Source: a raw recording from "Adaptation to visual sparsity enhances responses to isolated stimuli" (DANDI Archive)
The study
The authors image genetically targeted neurons of the motion-vision pathways in the optic lobe of living, head-fixed flies viewing light and dark patterns, and ask whether these neurons adapt to stimulus sparsity, that is, whether contrast changes are rare and isolated or dense.

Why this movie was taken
It is one recording of many across cell types, here direction-selective T4/T5 neurons; it was not chosen for what it shows. Female, 2-7 days old. SPARC labelling (nSyb-PhiC31, SPARC-I-GCaMP6f, R42F06) puts GCaMP6f in only a subset of these cells; brighter means more calcium. One optical plane. Top: fluorescence, background subtracted. Bottom: difference from each pixel's median in the clip (grey no change, white brighter, black dimmer). First minute of 17 min: 195 frames, each averaging 4 raw frames, about 0.31 s apart at the stated 13 frames/s (the file also gives a conflicting rate of 3). Stimulus identity and timing are not recorded; scale unknown; the view may be rotated or mirrored. Smoothed, fixed contrast; no motion or bleaching correction added to the authors' alignment. Speckle is photon noise, paired black and white edges may be motion, and faint stripes stray stimulus light.

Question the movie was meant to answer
Does calcium in the labelled neurons change during visual stimulation, and if so where and when?

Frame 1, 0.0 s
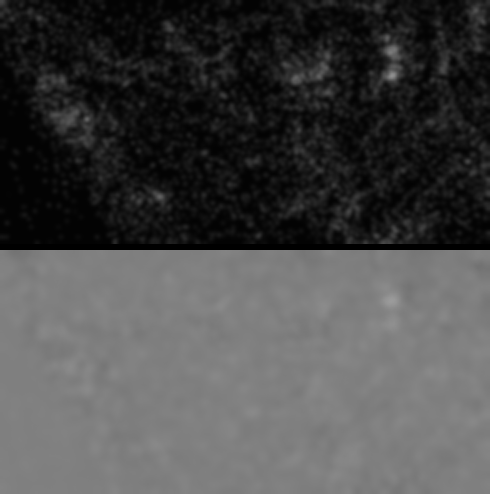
T4 and T5 neurons compute the direction of local motion in the fly's optic lobe. From other work, T4 dendrites in medulla layer 10 read moving light edges and T5 dendrites in the posterior lobula layer read moving dark edges [PMC7069908]. Each cell compares inputs from neighbouring points of the eye, so motion in its preferred direction depolarises it and opens calcium channels, and its axon carries the result to one of four direction-specific lobula plate layers. SPARC leaves GCaMP6f in only some of these cells, so one bright spot may be the arbor or terminal of one or a few neurons. The experiment asks whether such responses depend on how sparse the contrast changes are.

At this moment most labelled neurites sit near their usual calcium level: they glow faintly, probably because GCaMP6f is dim at low calcium, and the difference image is almost flat. The exception is a pair of adjacent varicosity-like spots, both slightly above their clip median and the upper a little more so, which suggests raised calcium in one small arbor. A dim band of labelled neuropil along the tissue edge is visible by its resting glow but sits at its median. Whether the active spot is answering a stimulus or firing spontaneously cannot be told, and the plane does not show whether it belongs to T4 or T5.

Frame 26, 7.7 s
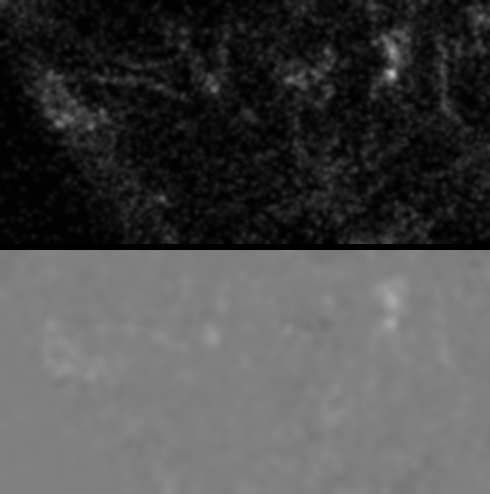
Calcium rises in brief, local episodes in different labelled neurites rather than across the whole population, as expected if each T4/T5 cell watches only a small patch of the visual field. Both paired varicosities were bright at 0.3 s. The lower one then peaked at about 0.6 s, together with a small hook below it, stayed raised to about 1.8 s and was near its median by 2.5–2.8 s, while the upper had already faded by 1.2 s. This decay over a second or two is slower than a single short calcium entry would need, so some drive may have continued. After a quiet few seconds, a thin neurite and small spots nearer the tissue edge rose weakly at about 6.5–6.8 s. Now both paired varicosities and the arbor around them have risen again, with a small spot at a bend in a neurite on the way to the tissue edge.

The pair's changing balance (both at first, the lower alone later, both now) leaves open two cells or two compartments, so one small arbor is not the only reading. Successive activation could reflect a pattern crossing neighbouring receptive fields, but without stimulus timing that is a guess. A thin process beside the pair brightens at 1.2 s and fades, too weakly to separate calcium from a slight focus change.

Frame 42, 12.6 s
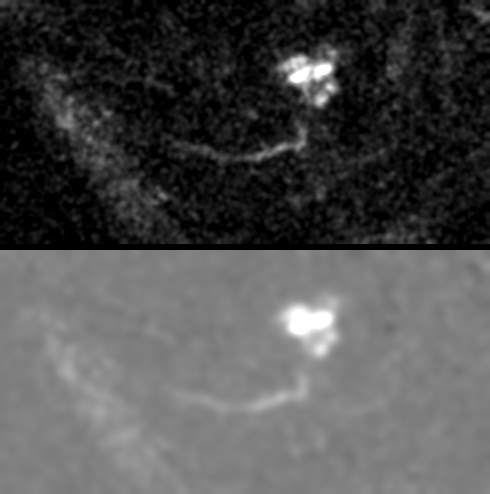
A single labelled arbor has now had by far the largest calcium rise so far, probably one strongly depolarised T4/T5 neuron. Its clustered varicosities glowed only faintly at 11.7 s and were intensely bright by 12.6 s. The arbor was already visible while dim, so a focus shift alone is unlikely. A curved neurite that turns toward it also lit up and probably belongs to the same cell, with depolarisation spreading along the process and opening calcium channels there too. The brighter varicosities could reflect more channels or simply more GCaMP6f-filled volume.

Before this, several separated sites became active together. At 8.0 s both paired varicosities surged, and within the same frame the tissue-edge neuropil rose with a thin neurite leading from it to a short bent process. That group peaked near 9 s and faded by about 11 s, while faint processes below the cluster and a small spot at the tissue edge rose with it. The lower varicosity was quiet by 8.9 s, but the upper peaked again alone near 10.2 s, so the pair probably contains two independently driven cells or compartments. Their near-simultaneous start hints at a shared input.

The pair stays quiet during the new event, so activity again switches between cells. Another stretch of edge neuropil began to rise at 12.0 s, two frames before the cluster, and is still raised. A preferred-direction stimulus could explain this, but spontaneous activity remains possible.

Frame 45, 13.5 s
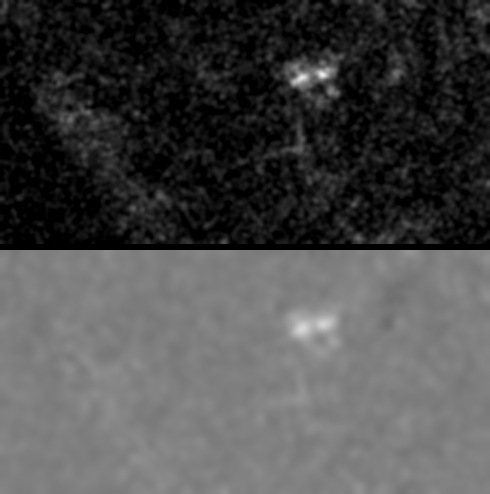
The depolarised neuron is recovering: calcium entry has probably slowed, so pumps and buffers now outpace it. The varicosities rose a little further to a peak near 12.9 s, fell clearly by 13.2 s and are now only moderately above their median. If the 13 frames/s rate is right, this sub-second fall fits calcium clearance filtered by GCaMP6f's own off-rate, so the drive on the cell was probably brief.

At the peak the neurite's short segment beyond the bend could be followed almost to the arbor, and arbor and neurite dimmed together, which strengthens the case for one cell. The neurite's far stretch is now nearly lost, while the part by the bend remains faint. Thin processes can clear calcium faster, but a weaker signal also sinks into noise sooner.

The tissue-edge neuropil was raised through 12.9 s and also subsided. That shared timing hints at a common visual input, though a small focus change could contribute to its weaker signal.

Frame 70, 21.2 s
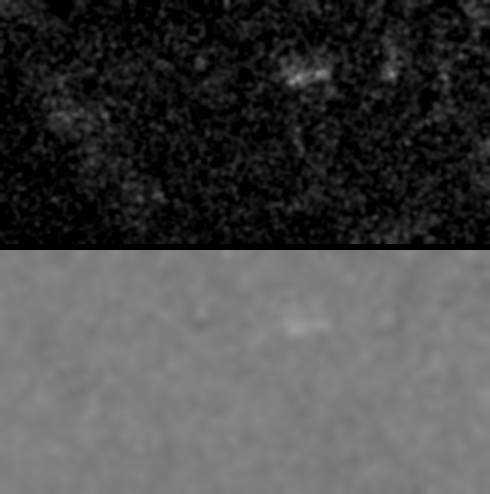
The strongly activated neuron returned to rest, stayed there for several seconds, and has since had a second, much weaker calcium rise that is already waning. Its varicosities were back near their median by 14.2–14.8 s, less than two seconds after their peak. This supports a brief drive followed by efficient calcium clearance, with no lasting plateau. From then to about 18.8 s the labelled cells were nearly quiet, so they show little sustained activity at rest.

By 19.4 s the same arbor was slightly raised. It peaked at about 20.6 s, at roughly a seventh of the first response, and at 21.2 s it is still faintly raised, most clearly in one varicosity. Its neurite shows no sustained rise. Weaker depolarisation would open fewer calcium channels and could leave the thin process below the noise. A less effective stimulus, adaptation or spontaneous input could each explain the smaller response.

The tissue-edge neuropil does not rise this time, so its earlier coincidence with this cell was not a fixed coupling.

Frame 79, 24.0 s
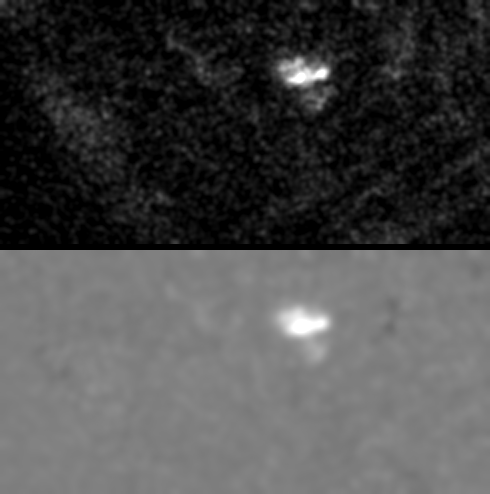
The same labelled neuron is again strongly depolarised, about 11 s after its first large response, so calcium entry now outpaces clearance. The weak rise at 20–21 s had almost gone by 21.5 s, making it a separate small fluctuation rather than the start of this event. The varicosities were only slightly raised at 22.8 s, clearly brighter by 23.1 s and are still climbing at 24.0 s. The first response was intensely bright within a frame, so this climb over about a second suggests continuing or gradually building synaptic drive rather than the kinetics of GCaMP6f alone.

A dimmer lobe beside the main cluster brightens with it, probably another part of the same arbor with less calcium entry or less of it in focus. The curved neurite that lit up with the cluster at 12.6 s does not rise this time, although the varicosities are already at well over half their earlier level. That weakens the suspected link: it may belong to another cell, or the thin process may only load with calcium when drive is strongest. A different faint, bent process beyond the cluster is just becoming visible.

The edge neuropil stays near its median, again separating the two signals. A repeated strong response shows that the first caused no lasting loss of responsiveness, though stimulus-driven and spontaneous input remain indistinguishable.

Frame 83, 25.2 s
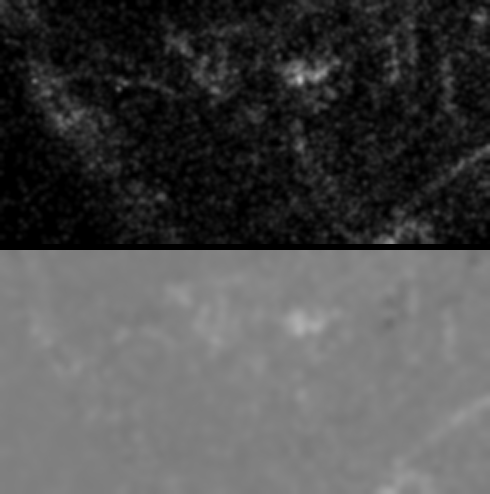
Neighbouring T4/T5 arbors have now fired in quick succession, and calcium clearance is winning in all of them. The strongly depolarised arbor peaked at 24.3–24.6 s, then fell steeply and is only modestly raised now. Beside it, a chain of varicosities went from barely visible at 24.0 s to intensely bright at 24.3 s, yet was already dimming at 24.6 s while the first arbor held. That separate timing suggests another cell with a briefer drive. A thin strand and a small spot next to the chain rose last, at 24.6 s. A moving pattern crossing adjacent receptive fields could produce this order, but that is a guess.

The faint bent process visible at 24.0 s lies where this chain lit up, so it probably belongs to this second arbor and was its first sign of activity. The curved neurite that lit up with the first arbor at 12.6 s stayed dark throughout, even at the arbor's peak.

A long straight process and a patch of neuropil far from both arbors are now weakly raised, as are other thin processes; a small focus shift could contribute.

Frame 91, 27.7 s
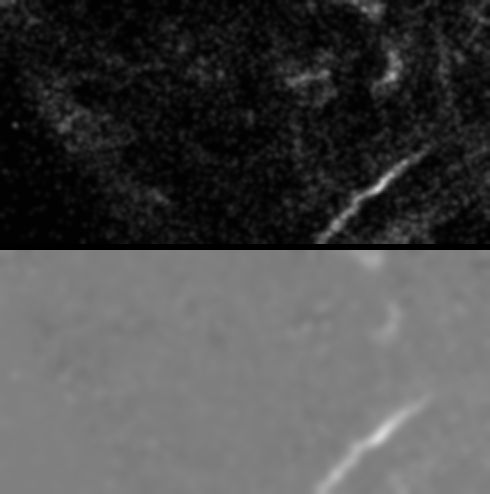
Activity has passed to other labelled T4/T5 neurites while the two recently active arbors return to near rest. The straight process that was weakly raised at 25.2 s strengthened by 25.5 s, which favours real calcium entry over a small focus shift. At the same moment a separate, gently curved neurite lit up abruptly; it peaked at 25.8 s and faded within about a second. A small spot at the plane's border flared to intense brightness at 25.8 s and decayed alongside it, so at least three separate places rose within two frames, perhaps through a shared input.

Another straight neurite now carries the strongest signal. It was barely detectable at 26.8 s, clear at 27.4 s and is brighter now. It runs parallel to the first straight process but is a distinct one, since a remnant of that process was still visible at 27.4 s. Calcium is raised along its whole visible length, probably because depolarisation spreads along a thin axon or dendritic trunk and opens channels throughout. The paired varicosities, now seen as one curved varicose segment, and a patch of neuropil beyond them rise too, perhaps from the same cell, though no connection is visible in this plane.

The tissue-edge neuropil stays near its median, so this is selective recruitment, but its cause remains unknown.

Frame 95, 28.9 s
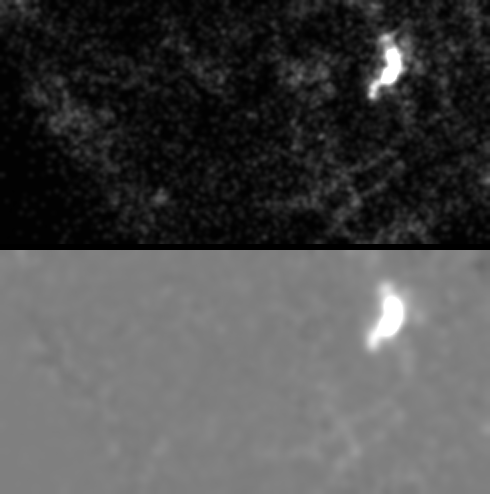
Calcium entry has surged in the curved varicose segment, while the straight neurite recovers. The segment's calcium climbed gradually from 27.7 s, reached a modest level by 28.3–28.6 s with its varicosities standing out individually, then jumped within one frame to intense brightness along its whole visible length, including its hooked end. A weak drive followed by a stronger one, perhaps recruiting more voltage-gated calcium channels, could produce these two phases. A second, overlapping cell joining late is also possible.

The straight neurite dimmed steadily and was almost lost by 28.9 s, with no rise to match the surge. This weakens my suggestion that it and the segment belong to one cell, though compartments of one cell can differ. The neuropil patch beyond the segment brightened until about 28.3 s and then faded, so it too separates from the surge.

Faint forked processes near the neurite hint at other weakly active cells, while the tissue-edge neuropil stays near its median.

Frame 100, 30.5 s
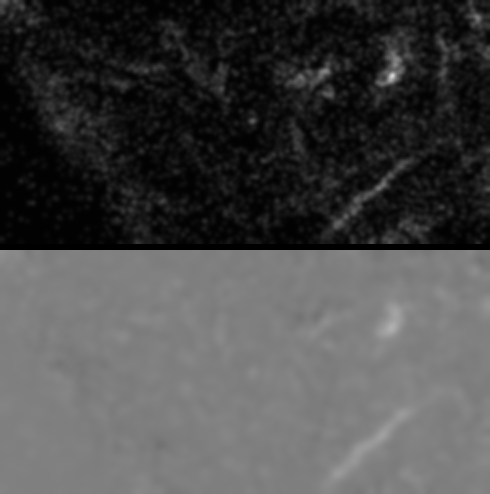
The varicose segment is clearing its calcium while a long thin T4/T5 neurite becomes active again. The segment dims over about 1.5 s without another surge; its hooked end fades first and one varicosity stays brightest, perhaps because it holds more calcium or more GCaMP6f.

The straight neurite was barely traceable at 28.9 s but raised along its whole visible length by 29.2 s. It peaks around 29.5–29.8 s and is still moderately raised now. Rapid spread of depolarisation along the process would produce this near-simultaneous rise. It follows the same course as the neurite that was strongest at 27.7 s, so it is probably that same process, active twice within about two seconds. Its second rise, one frame after the segment's surge, makes the case against a shared cell less secure, but timing alone cannot link them.

Far away, another thin neurite and nearby spots rise briefly at 29.8 s and are almost lost by 30.5 s; the same thin neurite rose weakly at 6.8 and 11.7 s. Slight refocusing may add to these weaker changes. The tissue-edge neuropil stays near its median, so recruitment remains selective.

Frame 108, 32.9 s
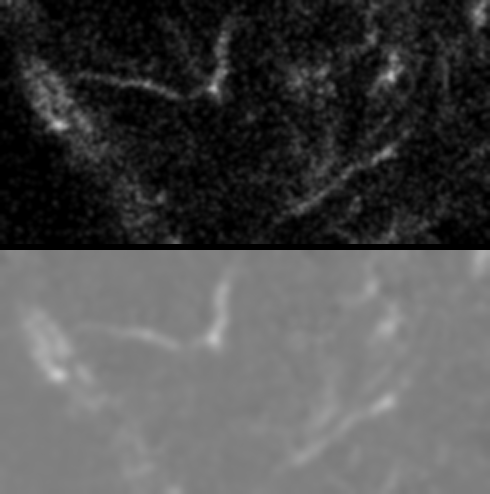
Calcium activity has widened from one arbor to several T4/T5 neurites at once. First, the varicose segment surged again: still modest at 31.4 s, it was intensely bright at 31.7–32.3 s, then fell to a modest level by now. Renewed brief drive would explain this second surge, and shows that the first left the cell responsive.

While that segment was still bright, a straight neurite rose by 32.3 s. It lies beside the process that faded after 30.5 s and follows a clearly different course, so it is probably a neighbouring cell.

The bent process, the tissue-edge neuropil and the thin neurite between them also began to rise, from about 32.0–32.3 s, and are now at their strongest so far. The same three rose together, more weakly, at 8–10 s. Their repeated shared rise and nearly continuous path suggest one cell, with depolarisation spreading between its compartments. A common visual input could recruit these separated cells; a focus shift might contribute, although the other varicose cluster stays near its median.

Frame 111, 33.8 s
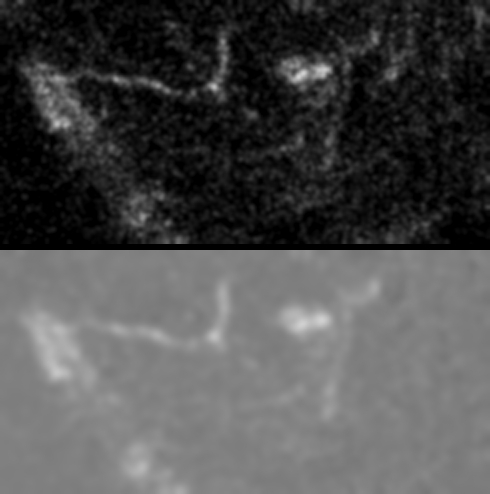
A varicose cluster has abruptly joined the activity, while the cell or cells along the tissue edge hold their calcium up. The cluster, still near its median at 32.9 s, remained dim through 33.5 s and was clearly bright one frame later, though still well below its earlier peaks. Its varicosities were already faintly visible in place, so a sudden burst of calcium entry fits better than refocusing. The curved neurite that lit up with this cluster at 12.6 s is faintly raised too.

The edge neuropil, thin neurite and bent process have stayed raised together for well over a second, strongest near 33.5 s. The neurite can now be followed into the neuropil's upper end, which strengthens the one-cell idea. Continued drive probably balances clearance there. A second patch further along the edge rose from about 33 s, perhaps another arbor.

The straight neurite had nearly faded by 33.5 s, as a long process passing beside the cluster became traceable. That process rose before the cluster but changed little during its surge, so a link between them remains a guess. A shared stimulus could still recruit these cells in sequence.

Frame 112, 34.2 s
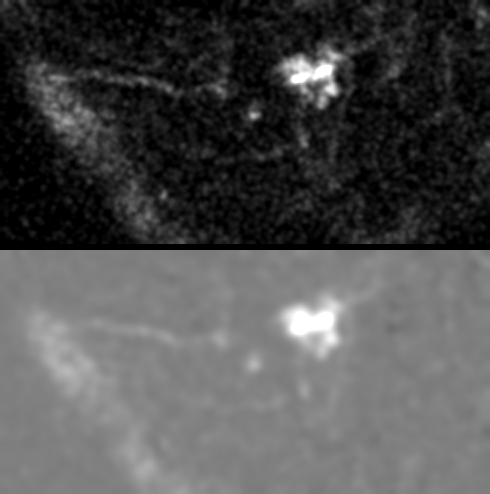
The varicose cluster's calcium has risen steeply again within one frame, so entry still outpaced clearance and now involves more of the arbor. Its two main varicosities are far brighter than at 33.8 s, close to their level at 12.9 s. A lower lobe that was barely visible has become bright, probably as depolarisation opens channels there too. Its later rise could mean weaker or delayed calcium entry, or a second, overlapping cell. The curved neurite that accompanied this cluster at 12.6 s stays only faintly raised, so the cluster can respond almost as strongly with little calcium in that process.

The cell or cells at the tissue edge are recovering. The thin neurite has dimmed and the upright part of the bent process is nearly lost within one frame, while the neuropil stays moderately raised. Faster clearance in thin processes could explain this, but the neuropil's changed outline and a newly sharp small spot suggest that a slight focus shift contributes.

The long process beside the cluster has almost faded as the cluster surges, which weakens the case for a link between them.

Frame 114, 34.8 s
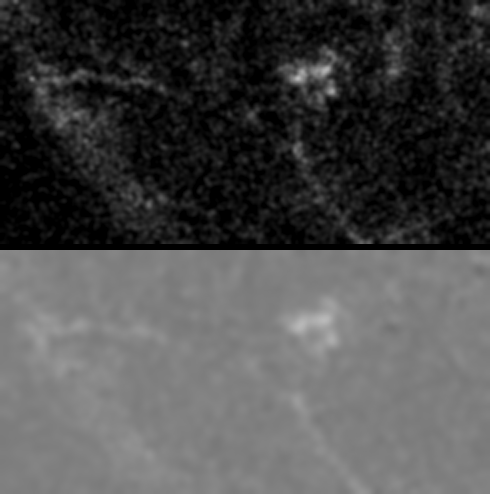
The varicose cluster has switched from calcium entry to clearance after peaking at about 34.2 s. Its main varicosities and lower lobe dimmed together, steeply by 34.5 s and further to a modest level now. This shared sub-second fall fits the end of a brief drive and favours one arbor over two overlapping cells, without settling it.

As the cluster recovers, a thin neurite running away from just below it has become raised. Only a short piece showed at 34.2 s, but it can now be followed over a long stretch. Its upper piece lies on the short stem that lit up with the cluster at 12.6 s, so it could be the cluster's own process, but its rise during the cluster's decay fits a neighbouring cell at least as well.

The tissue-edge neuropil keeps fading, consistent with clearance. Its thin neurite dimmed, then partly reappeared along a slightly altered course while the small spot beside the cluster nearly vanished, so slight refocusing may affect all these weak signals, including the new neurite.

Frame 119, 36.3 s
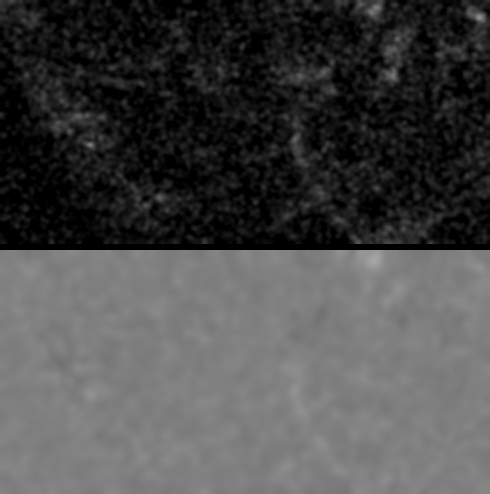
The labelled T4/T5 population is settling back toward rest, with one thin neurite holding its calcium up longest. The varicose cluster was only slightly above its median by 35.1 s, completing its recovery within about a second of its peak, as expected once a brief drive ends. The tissue-edge neuropil and its neurite followed by about 35.4 s; their last traces sit beside small paired light-dark edges, so a slight shift affects them.

The curved neurite below the cluster stayed raised along its length, was clearest at 35.4–36.0 s and has nearly faded now. Thin processes often clear calcium quickly, so outlasting the cluster suggests continued or separate drive and favours a neighbouring cell. Its upper end does point toward the cluster, however, so one cell with differently driven compartments remains possible.

A small spot at the far border of the plane has climbed slowly since about 35 s. It lies where a patch of neuropil brightened at 27–28.6 s, so the same arbor is probably becoming active again, though refocusing could produce so weak a change.

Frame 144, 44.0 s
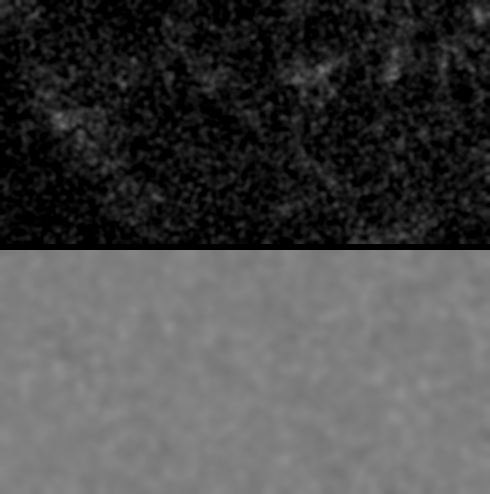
The labelled T4/T5 population has fallen nearly silent after one more local calcium event. The small spot at the far border, which had been climbing slowly, became intensely bright by 36.9 s and peaked at 37.2–37.5 s, so its weak early rise was probably the start of real calcium entry. It dipped at 37.8 s, rose a little at 38.2 s, was still moderately raised at 38.8 s and almost at its median by 40.0 s. This recovery is slower than the varicose cluster's sub-second fall, and the dip and second rise suggest that drive briefly returned; only part of the arbor lies within the plane.

Thin, forked processes below the varicose cluster were also weakly raised at 37.5 s and mostly lost by 38.8 s, too faint to assign to a cell.

From 40.0 s to now, no arbor rises clearly. The cluster and tissue-edge neuropil keep their faint resting glow, so loss of focus is unlikely to explain the quiet. The cells probably lack effective excitatory drive, but whether the stimulus paused or simply missed their preferred directions or receptive fields is unknown.

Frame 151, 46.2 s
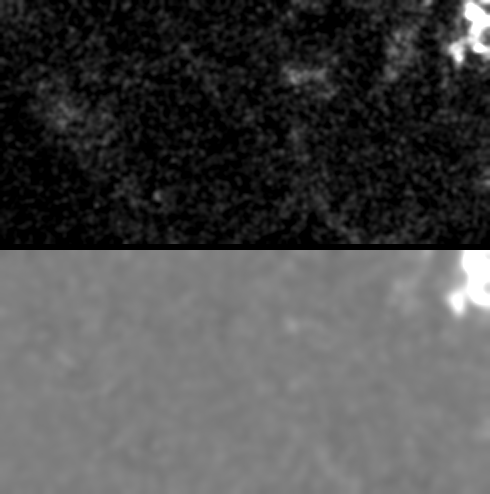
The quiet ended when one labelled arbor at the border of the plane was strongly depolarised, and calcium entry there has kept pace with clearance since. It was near its median at 44.9 s, then intensely bright throughout its visible varicosities by 45.5 s, and it shows no clear fall by 46.2 s. A faint resting glow already marked part of this arbor at 44.0 s, so a burst of calcium entry fits better than refocusing.

The response has outlasted the sub-second surge and fall of the varicose cluster, which suggests longer or repeated drive. Its display brightness is saturated, however, so a modest decline could be hidden. The rounded varicosities, one group looping around an unlabelled gap, could be synaptic boutons, but only part of the arbor lies in the plane.

A neighbouring patch of labelled neuropil is weakly raised by 46.2 s, perhaps a second cell sharing the input. The tissue-edge neuropil stays near its median, so recruitment is again selective, whether visual or spontaneous.

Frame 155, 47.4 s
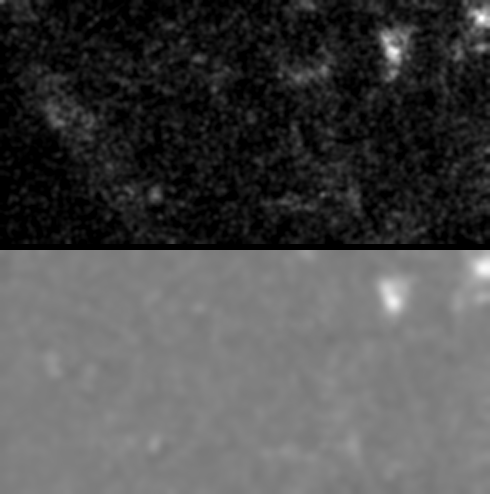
Calcium entry has slowed in the border arbor while a neighbouring arbor takes over, so excitation has again shifted between nearby parts of the T4/T5 population. The border arbor dims clearly from 46.8 s, and its varicosities separate as the glow recedes. By 47.4 s the one nearest the neighbour is almost at its median, while the uppermost is still clearly raised. This unevenness could reflect different calcium loads or GCaMP6f volumes. The fall takes over a second, slower than the varicose cluster's, which fits a larger calcium load or drive that tapers off.

The neighbouring patch, only weakly raised at 46.2 s, gained a bright spot by 46.5 s, then strengthened into a compact wedge that is still high now. It has the place and outline of the upper varicosity that was active alone at 10.2 s, while the hook-ended segment directly below stays at its median. The upper site is therefore probably a separate cell, or a compartment with its own drive, overlapping the hook-ended arbor. A pattern moving between adjacent receptive fields could produce the order of border arbor then wedge, but so could independent spontaneous activity.

Thin processes below the varicose cluster have begun to rise at 47.1–47.4 s; they are too faint to assign to a cell.

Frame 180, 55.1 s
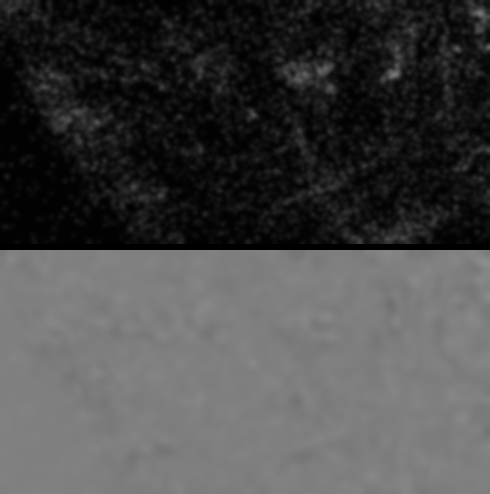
Calcium activity moved through several sets of T4/T5 neurites, then the labelled population fell quiet again. As the wedge-shaped arbor cleared its calcium from 47.7 s, the tissue-edge neuropil, its thin neurite and the bent process began to rise together. They peaked at about 48.6–48.9 s, were weakening by 49.8 s and were nearly at rest by 51.1 s. This repeats, with the same outline, the grouping seen near 9 and 33 s, strengthening the case that they are compartments of one cell depolarising together, though shared input remains possible. The thin processes below the varicose cluster peaked alongside its start, at about 47.7 s.

A curved neurite below the varicose cluster rose by 49.2 s, was clearest at 49.8–50.8 s and fell by 51.7 s, while the cluster stayed near its median. It shares its upper course with the neurite active at 35 s but bends away along a different path, so it is probably another branch or another cell. An oblique process meeting its lower end was brightest at 50.8 s, while the curved neurite was still high, and remained raised until about 53 s. It follows the course of the straight neurite active at 27.7 and 29.5 s, so it is probably that cell again, and its longer response suggests a crossing neighbour rather than a branch.

By 53.8–55.1 s only faint resting glow remains, consistent with little effective drive. A moving stimulus could recruit these neurites in turn, but spontaneous activity could too.

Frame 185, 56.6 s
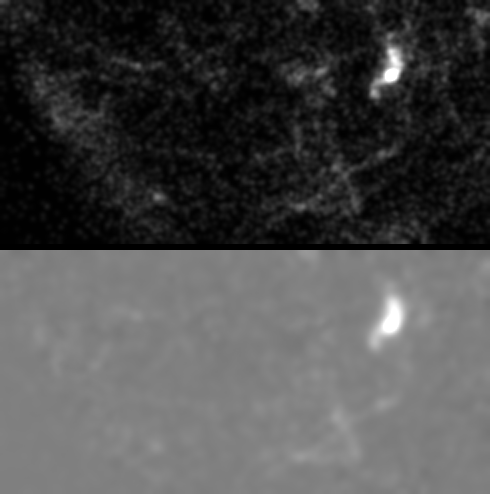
A hook-ended varicose arbor, probably the curved segment that surged at about 28.9 and 31.7 s, is strongly depolarised again, ending the quiet period. It kept only its resting glow through 56.0 s, then became intensely bright by 56.3 s along its visible length, hook included, and remains so. Because the dim arbor was already in view, sudden calcium entry fits better than refocusing. No gradual climb precedes this surge, so the weak first phase at 28 s is not a required step; a stronger or more synchronous input could drive the cell straight to high calcium.

Thin, forked processes below the arbor rose faintly at 56.3 s and are clearer now. They could be this cell's neurites, with weaker or smaller-volume signals, but no continuous link is visible, so neighbouring cells sharing its input remain possible. The varicose cluster stays near its median, so recruitment is still selective. Weak spots near the tissue edge are too faint to interpret.

